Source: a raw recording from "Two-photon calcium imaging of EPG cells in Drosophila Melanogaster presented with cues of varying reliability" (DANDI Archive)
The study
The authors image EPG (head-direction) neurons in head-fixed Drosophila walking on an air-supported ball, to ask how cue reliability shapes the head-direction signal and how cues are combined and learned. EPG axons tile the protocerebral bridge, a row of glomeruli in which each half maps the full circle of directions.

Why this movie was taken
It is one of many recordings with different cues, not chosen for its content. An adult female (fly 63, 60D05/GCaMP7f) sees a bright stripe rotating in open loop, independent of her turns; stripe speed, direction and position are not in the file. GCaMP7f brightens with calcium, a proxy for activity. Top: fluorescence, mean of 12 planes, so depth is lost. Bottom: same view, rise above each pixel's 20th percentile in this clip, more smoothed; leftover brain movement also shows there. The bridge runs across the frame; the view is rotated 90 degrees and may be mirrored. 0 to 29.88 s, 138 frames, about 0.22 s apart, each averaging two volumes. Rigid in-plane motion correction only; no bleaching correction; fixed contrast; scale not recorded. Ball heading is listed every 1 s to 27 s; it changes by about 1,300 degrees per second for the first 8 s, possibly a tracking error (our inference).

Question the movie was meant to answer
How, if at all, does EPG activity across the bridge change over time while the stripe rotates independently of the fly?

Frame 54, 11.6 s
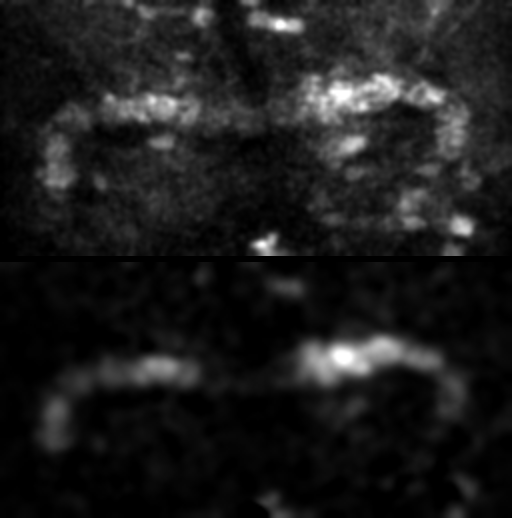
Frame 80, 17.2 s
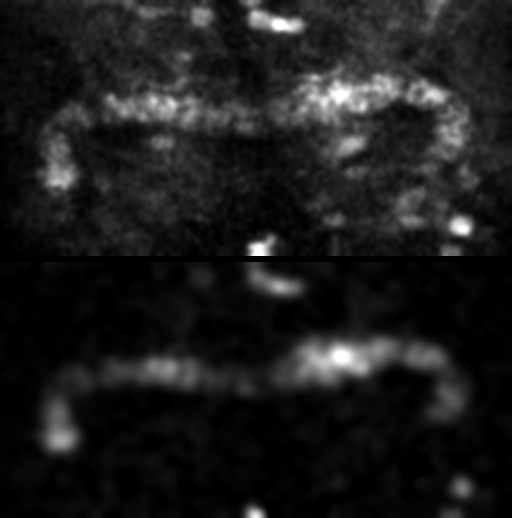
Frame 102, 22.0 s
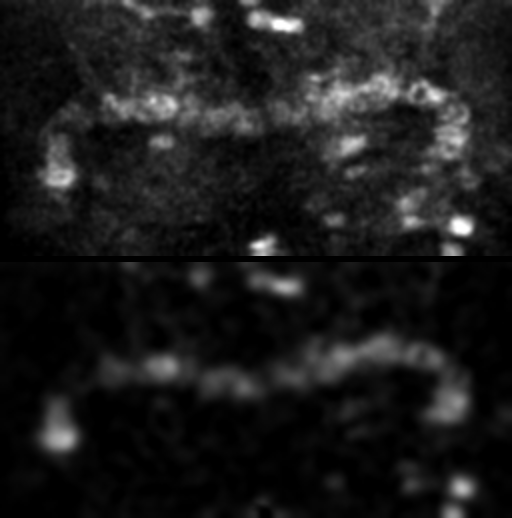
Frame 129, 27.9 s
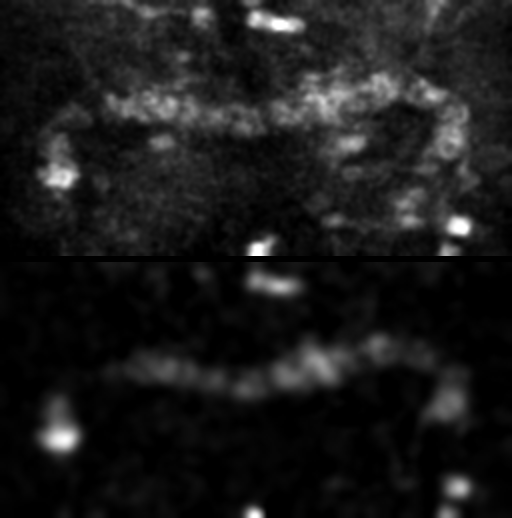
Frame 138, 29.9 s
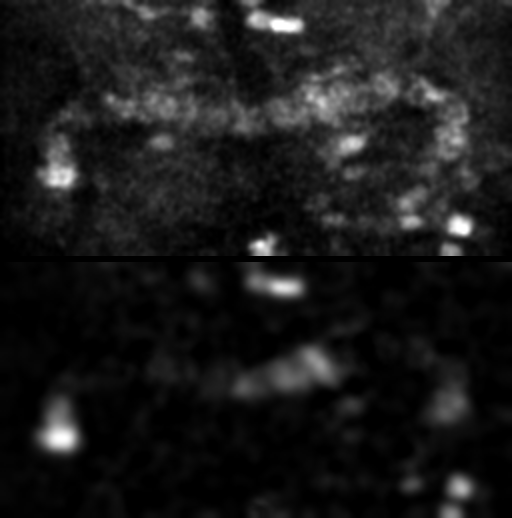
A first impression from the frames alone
An off-bridge spot pulses in step with one bump position and may be a direction-tuned EPG cell body. The spot is brighter in the rise panel when the innermost-glomeruli/far-limb pair is active (15.3, 17.0, 18.8, 24.6, 26.4, 28.1, 29.9 s). It is dimmer when the original pair is active (16.1, 17.9, 23.8, 25.5, partly 27.3 s). The notes treat such spots as static controls. Known anatomy places EPG cell bodies outside the bridge and gives each cell one direction, so inference is that this is one or a few EPG somata tuned to that heading. That would give a single-cell readout of the bump. The spot at the opposite lower lateral edge mostly shows a slow rise without obvious phase locking, which argues against shared motion alone. The sampled phases are sparse and the contrast is modest.

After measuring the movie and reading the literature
Off-bridge bodies follow direction, but late
In one fly, four round bodies beside the compass structure, probably compass-neuron cell bodies, brighten each time the direction signal passes one point, but roughly a third of a second after the nerve endings do.

Limits first: the lag below comes from one fly and two recordings, all 12 planes are averaged, axial movement is unmeasured, and cell identity is inferred.

EPG neurons send axons to the bridge and keep their cell bodies outside it. The first reader saw an off-bridge spot brighten with one bump position and asked whether it is a direction-tuned soma.

The pulsing is real. The spot is a row of about four round bodies. From about 9.5 s they rise slowly and carry a 1.9 s modulation; the central body reaches 51 raw units, 5.9 times neighbouring frequencies, with consistent phase over nine cycles (R 0.98). The left body is weaker (R 0.59). One other body is flat in both movies, a second in the main movie only, and a lower-right group cycles at roughly opposite phase. In-plane motion at this frequency is about 0.03 px, and surrounding tissue modulates by 1-3 units.

The decisive test was the same fly's other recording, where the bump runs the other way at half speed. Without delay, the phases in the two must add to one constant. All 26 bridge sites do, within 0.06 cycle. All four spot bodies miss it by 0.28-0.32 cycle, always late, and 0.25-0.29 after local background subtraction. Expressed as a delay this is 0.36-0.41 s. Plane timing within a volume can supply at most about 0.11 s. Averaging two volumes per frame, percentile subtraction and spatial smoothing treat bridge and bodies alike, so they should not create the lag. Plane averaging can mix cells.

How the signal is delayed is unsettled. Fits give time constants from 0.3 to 1.8 s, the right body is fitted poorly (R2 0.28), and delay scans give 0.3 to 1.2 s. Indicator kinetics, soma calcium and a second, slower process cannot be told apart.

After correction, the preferred position is the innermost right glomeruli and the left limb tip, close to the pair the reader named. So the interpretation is largely right about direction tuning, wrong about 'in step', and unproven about 'single cell': the left body varies independently, but the other three remain correlated (0.31-0.72).

In three other flies the result is mixed: two spots lag by 0.3-0.5 s above chance, others do not, and one leads.

The source paper masks the bridge, and the passages I read do not discuss somata. The nearest opened paper reports long soma calcium in Kenyon cells. What may be new is the lateness of EPG-like cell bodies behind the axons, in one fly: modest, and a caution against using such spots as static controls.

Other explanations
(1) Stripe-locked brain motion (about 4%): in-plane motion is 0.03 px, and phases differ between bodies. Axial motion is untested.
(2) Scattered bridge light (about 3%): the local annulus modulates by 1-3 units against 14-111 in the bodies, and round C, left and right does not lag.
(3) Plane timing within a volume: real but too small for the spot; at most about 0.11 s, or 0.085 cycle, leaving at least about 0.19 of 0.28. It could explain about half of the lag of the lower-right bodies (0.14-0.23).
(4) Neurites or a tract instead of somata (about 10%): bodies look round, but planes are averaged.
(5) Somata of another 60D05-positive type (about 8%): not excluded.
(6) Direct visual response: stripe and bump are locked in open loop, so these movies cannot separate it from heading.
(7) Indicator kinetics or saturation rather than soma calcium: cannot be separated; the lag is in fluorescence.
(8) A single-cell readout: not shown. After removing the cycle, the left body is independent of the other three (r -0.15 to 0.02), but C, edge and right remain correlated (0.31-0.72), so mixing or common activity remains; at least two separable units.

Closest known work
Nearest opened: PMC5960692 (passages). Drosophila Kenyon-cell somata keep odour-specific calcium for seconds after the odour, unlike other compartments. Same: compartment comparison with GCaMP, long soma signals. Different: cell type, odour pulses, no direction and no phase lag. Left as new: the sign of the soma-to-axon lag for a rotating direction signal, in 1 fly.
PMC5440168 (passages): somatic patch recordings of P-EN neurons beside neuropil calcium imaging, broadly in agreement. Different: P-EN, electrical.
PMC10881393 (passages): EPG bump imaging in neuropil; no EPG soma calcium in passages seen.
PMC10166860 (abstract only): zebrafish heading bump.
PMC6664352 (title and opening only): review of soma, axon and dendrite calcium.
From memory, not checked: whole-cell EPG recordings at the soma show heading tuning (Fisher 2019) and Seelig and Jayaraman 2015; the ids I recalled were not in the open collection. They make EPG soma tuning expected. The literature search covers open papers only.

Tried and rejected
Treating off-bridge spots as static controls: rejected for 8 of the 10 bodies measured. Shared in-plane motion and bleed-through: rejected. 'In step': rejected in this fly. One time constant for all bodies: not supported; 0.2 to 1.8 s among well-fitted and right bodies, with (145,12) and (462,227) at the 4 s limit of the scan. Single-movie delay scans: uninformative in the main movie, where C, edge and right are at or below the circular-shift null, as expected for a periodic signal; in the second movie all three pass at +0.5 to +1.2 s. Extension to other flies: tried, mixed, one counter-example at -1.5 s. Blob survey was not corrected for multiple testing. Single planes and axial shifts: not available.

